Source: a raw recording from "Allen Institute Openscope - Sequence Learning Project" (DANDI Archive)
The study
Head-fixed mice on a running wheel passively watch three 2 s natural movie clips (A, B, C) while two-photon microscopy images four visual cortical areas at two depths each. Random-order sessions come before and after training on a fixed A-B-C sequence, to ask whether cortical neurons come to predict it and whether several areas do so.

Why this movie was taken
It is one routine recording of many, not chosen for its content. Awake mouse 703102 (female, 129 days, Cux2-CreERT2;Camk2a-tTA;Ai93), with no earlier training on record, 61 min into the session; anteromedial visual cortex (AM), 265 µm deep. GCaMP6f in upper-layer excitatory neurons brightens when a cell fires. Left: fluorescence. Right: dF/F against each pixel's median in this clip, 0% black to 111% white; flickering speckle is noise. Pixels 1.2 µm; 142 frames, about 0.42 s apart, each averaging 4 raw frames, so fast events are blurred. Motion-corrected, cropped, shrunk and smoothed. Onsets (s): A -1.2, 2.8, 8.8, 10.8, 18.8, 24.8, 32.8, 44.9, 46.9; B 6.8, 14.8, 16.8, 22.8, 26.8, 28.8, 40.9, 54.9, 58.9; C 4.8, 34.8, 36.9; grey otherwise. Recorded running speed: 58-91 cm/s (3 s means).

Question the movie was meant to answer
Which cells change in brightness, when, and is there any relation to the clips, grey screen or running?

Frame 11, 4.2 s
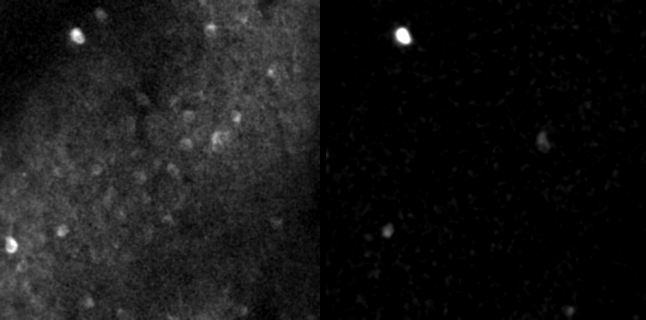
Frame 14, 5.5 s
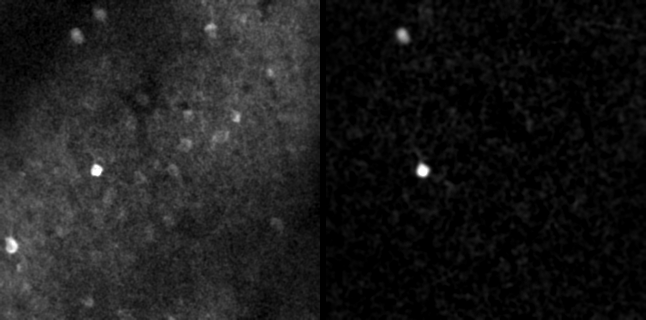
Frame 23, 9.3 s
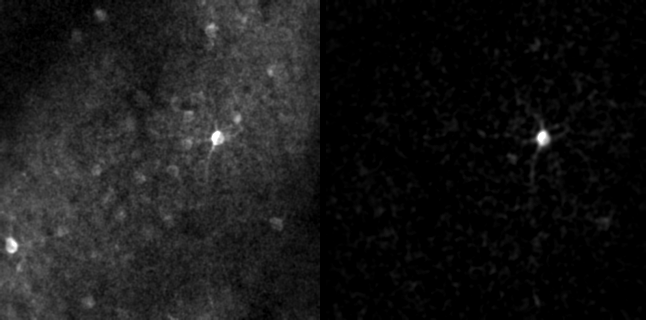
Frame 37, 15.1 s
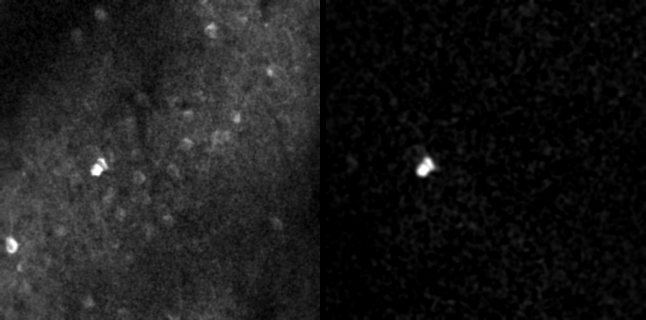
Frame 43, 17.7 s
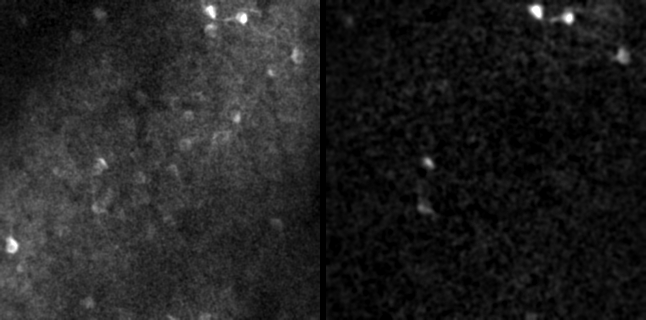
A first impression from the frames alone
The A neuron's dendrites light when A follows another clip, but hardly when A follows grey. Seen: dendrites are lit when A follows B (9.3, 19.4, 25.2 s) or A (11.4, 47.1 s). When A follows grey, the soma brightens with no dendrites (3.4, 33.7 s) or only faint stubs (45.4 s). All eight presentations with known context sort this way, at overlapping delays of about 0.2-0.9 s. Established: contrast or luminance adaptation usually predicts a weaker response after another clip than after grey. Inference: a preceding clip may increase burst firing or dendritic excitability in this untrained mouse, so context sensitivity could exist before sequence training. Eight trials, 0.42 s sampling and display saturation keep this tentative.

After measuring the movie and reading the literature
One neuron's clip response was smaller after grey
In one minute of recording, one mouse visual-cortex neuron brightened less to film clip A in the 3 showings after a blank screen than in the 5 after another clip, but its dendrites lit up in all 8, and what is probably the same cell did not follow this rule twelve days later.

The context rule failed in the only other movie that could test it, and the decisive test, every A of the session from unaveraged frames, could not be run here.

What is seen is one neuron in anteromedial cortex that answers clip A in 8 of 8 presentations of known context. The first reader saw its dendrites light after a clip but hardly after grey. In the pixels they light after grey too, in 3 of 3 trials: 142, 137 and 170 raw units, above every quiet frame and above most or all rotated masks, against 202-280 in the 5 trials after a clip. The first grey trial is the least secure. The soma was also smaller after grey: 0.88, 1.13, 1.69 against 1.81-2.44. With 3 against 5 trials the smallest possible permutation p is 1/56, and the pattern was picked by eye. Unsaturated decay frames agree; never-saturated rim pixels overlap by one trial.

The dendrite-to-soma ratio after grey was 1.05 times that after a clip, interval 0.69-1.62. A separate dendritic mechanism is therefore not needed, though a modest one is not excluded. Dendrite and soma did not track each other within the 5 clip trials (r=-0.78), so their agreement rests on the difference between groups. Back-propagating spikes are inferred. Strong soma-dendrite coupling, with small events fading, is described in layer 5 (PMC6974354).

Could processing have produced it? Clipped display contrast did produce the all-or-none look. Averaging 4 raw frames blurs events, but frame phases overlap between groups. There is no depth projection; focus, position and running were similar. The one-minute excerpt, with only 3 grey trials, could by chance produce the sorting. A second A cell just below was not reduced after grey.

Twelve days later, in what is probably the same cell, soma responses did not differ by context (difference 0.00; 2 grey, 7 clip trials), though that mouse was trained and stationary. Clip-preferring cells elsewhere had mixed signs. Against chance, clip-preceded responses in the first session were tight (CV 0.11). I put chance or ordinary variation at 55% and real history dependence of this cell at 40%. The nearest known result, opened, is that layer 2/3 V1 cells in running mice sensitise about as often as they depress (PMC8873261). What remains new is only a possible, unreplicated clip-to-clip facilitation in one cell. The record reports none of this and no source paper was found.

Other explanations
1) A preceding clip raises dendritic excitability or bursting (first reader). Against: pooled dendrite/soma ratio 1.05. For: interval 0.69-1.62 leaves room for a modest effect, and within-clip trials do not track soma (r=-0.78, n=5). Only near-soma dendrites are in plane and frames last 0.42 s. About 5%.
2) History dependence of firing: sensitising adaptation or a response to the clip-to-clip transition. For: separation in 8 trials, tight clip responses. Against: 0 of 1 testable repeat, though that mouse was stationary, trained and 12 days older, so not a clean refutation. About 40%.
3) Focus, motion or frame phase. Against; cell below not reduced. Under 3%.
4) Display saturation or threshold. Explains the apparent all-or-none dendrites, not the graded soma difference (unsaturated decay).
5) Carry-over from the previous A. Cannot explain the 3 after-B trials; before the 2 A-after-A trials the rim was at baseline (-67, -15), with a faint soma residual visible. Under 3%.
6) Contamination by the A cell below: adds light in grey trials, so works against the effect.

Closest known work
Nearest: PMC8873261 (passages opened). Layer 2/3 V1 pyramidal cells in running mice depress or sensitise over 10 s of high-contrast grating, in similar numbers. Same: layer 2/3 excitatory cells, GCaMP6f, recent stimulation can raise gain. Differs: V1, gratings, within-stimulus adaptation, no dendrites or clip order. Left as new: only an unreplicated possibility in one AM cell that a clip facilitates the next clip.
PMC6974354 (passages opened): strong soma-dendrite calcium coupling in awake V1; about 40% of somatic events attenuate with amplitude and distance. Same: small somatic events look weak in dendrites. Differs: layer 5, apical tuft. Nothing new is left for the dendrite part beyond cell type and area.
PMC8397750 (passages opened): V1 natural-movie episodes keep their timing while gain changes, mainly across weeks and less within a week; so it supports the day-to-day change better than variation inside one minute. One movie always preceded by grey, no context test.
PMC10860604, PMC10192216 (not opened, search text only): OpenScope somata versus distal apical dendrites; other stimuli and compartments.

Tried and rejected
Absent dendrites after grey: rejected in 3 of 3 trials, least securely at 2.8 s. Large dendrite-specific modulation: not found; a modest one is not excluded. Focus, motion, phase, running, trial order: no relation. Saturation as sole cause of the soma difference: rejected, although rim ranks overlap by one trial. Contamination from below: present, opposite direction.
Cell identity in rec_16015736: image registration r=0.60; the transferred dendrite mask gives 127 against a rotated/mirrored null of 31 SD 39, p=0.044, with some rotations higher (maximum 158). So 'probably', not certainly, the same cell. Its soma peaks are partly saturated and a second bright cell overlaps.
The bleed ratio in a check came out near zero (0.003), so the lower cell's values are nearly raw. The ROI context index uses loose criteria and few trials; weak evidence only.

